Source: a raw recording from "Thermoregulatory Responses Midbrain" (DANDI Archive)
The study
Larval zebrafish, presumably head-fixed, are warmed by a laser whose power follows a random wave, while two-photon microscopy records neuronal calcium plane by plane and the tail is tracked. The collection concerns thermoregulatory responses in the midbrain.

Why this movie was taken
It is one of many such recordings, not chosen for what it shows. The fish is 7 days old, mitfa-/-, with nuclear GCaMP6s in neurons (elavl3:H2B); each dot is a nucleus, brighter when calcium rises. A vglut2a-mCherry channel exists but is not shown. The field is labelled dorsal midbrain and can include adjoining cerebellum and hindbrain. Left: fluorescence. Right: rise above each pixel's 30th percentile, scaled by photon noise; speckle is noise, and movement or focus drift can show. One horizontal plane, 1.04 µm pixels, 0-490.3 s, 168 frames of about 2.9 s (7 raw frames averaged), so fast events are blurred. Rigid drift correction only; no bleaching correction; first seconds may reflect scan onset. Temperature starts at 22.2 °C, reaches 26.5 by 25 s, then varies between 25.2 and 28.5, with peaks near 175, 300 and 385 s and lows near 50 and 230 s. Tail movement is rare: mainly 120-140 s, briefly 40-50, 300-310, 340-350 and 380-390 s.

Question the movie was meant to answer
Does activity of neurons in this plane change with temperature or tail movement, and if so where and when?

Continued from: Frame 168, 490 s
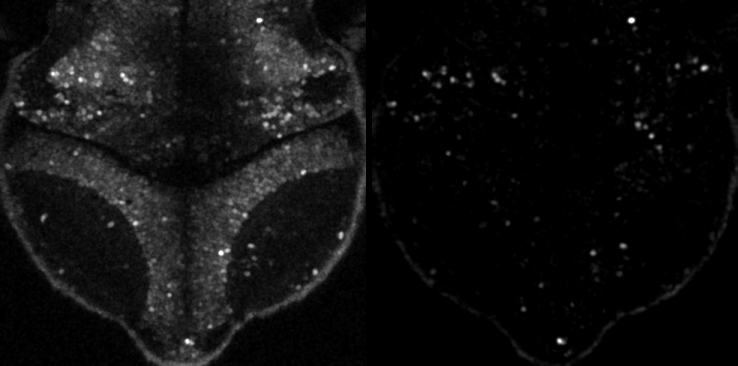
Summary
The tectum in this larva combines two kinds of activity. Scattered neurons along the neuropil border and rostral midline of both lobes fire whenever the fish warms, near 20, 60, 82, 165, 250, 300, 332 and 385 s, and more weakly near 110 and 449 s; they fall quiet as it cools. Superimposed are dense local assemblies, mostly confined to one lobe, at 62, 88, 129, 144, 223, 244-250, 291, 302 and 449 s. Most fade within about 10 s, which suggests local excitation followed by a self-limiting shutdown, though neither mechanism is visible. A widespread tectal signal at 0 s, probably a scan-onset response, was gone by 9 s. In the hindbrain or cerebellum, medial neurons on both sides rose with tail movement at 47 and 126-141 s. Lateral cells on one side fired during warming, while a lateral cluster on the other fired mainly near temperature lows. Nuclear calcium lags spiking, so firing began earlier than the signal suggests.

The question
Yes, for both temperature and movement. About 30 of some 900 measured nuclei, nearly all tectal, followed temperature in both halves of the recording (correlation above 0.4 in each). When temperature records from five other fish were substituted, at most one nucleus did so. The link remains when movement periods are left out, and focus was allowed for. A further 27 followed the rate of warming, against at most one with substituted records; most were in hindbrain or cerebellum, more on one side. The opposite lateral cluster was raised near the lows at 349, 432 and 461 s, and less strongly near 317 and 370 s. Movement is clearest in medial hindbrain or cerebellar neurons: the same sites were active at 47 and 138 s, but only weakly or not at all in the three other brief movements. Hindbrain midline cells rose at 308 and 388 s instead. Dense tectal assemblies followed neither variable reliably: several came near warm peaks (62, 88, 250, 302, 449 s), but those at 144 and 223 s came during cooling. These are correlations in one plane of one fish. They cannot separate warmth sensing from arousal or light from the heating laser, nor motor command from feedback.

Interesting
1. Scattered tectal neurons, intermixed with quiet neighbours, followed warming without tail movement (164, 332 s). The tectum may receive thermal as well as visual input. I am confident of the correlation, less so that it is sensory. Two of three other larvae checked also held more such cells than substituted temperatures predict. Warming in darkness, with trigeminal neurons ablated, would test the route.

2. Lateral hindbrain or cerebellar cells on one side fired during warming (382 s), and a cluster on the other near temperature lows (349, 432, 461 s). Separate populations could signal the two directions of change. I am fairly sure of the timing; the left-right difference may reflect a tilted plane. The late cluster used largely the same cells each time, but not those that outlasted the main swim at 144-161 s, so a lasting swim memory is not needed to explain its return. Volumetric imaging with isolated warm and cool steps would test this.

3. One caudolateral tectal patch fired at 88 and 302 s with a similar pattern of active nuclei, and a neighbouring caudomedial patch at 62 and 250 s. These look like preferred, recurrently connected assemblies, as described for spontaneous tectal activity in other larvae [PMC6021757], perhaps made more excitable by warmth. Stimulating a few members at constant temperature would test for recruitment.

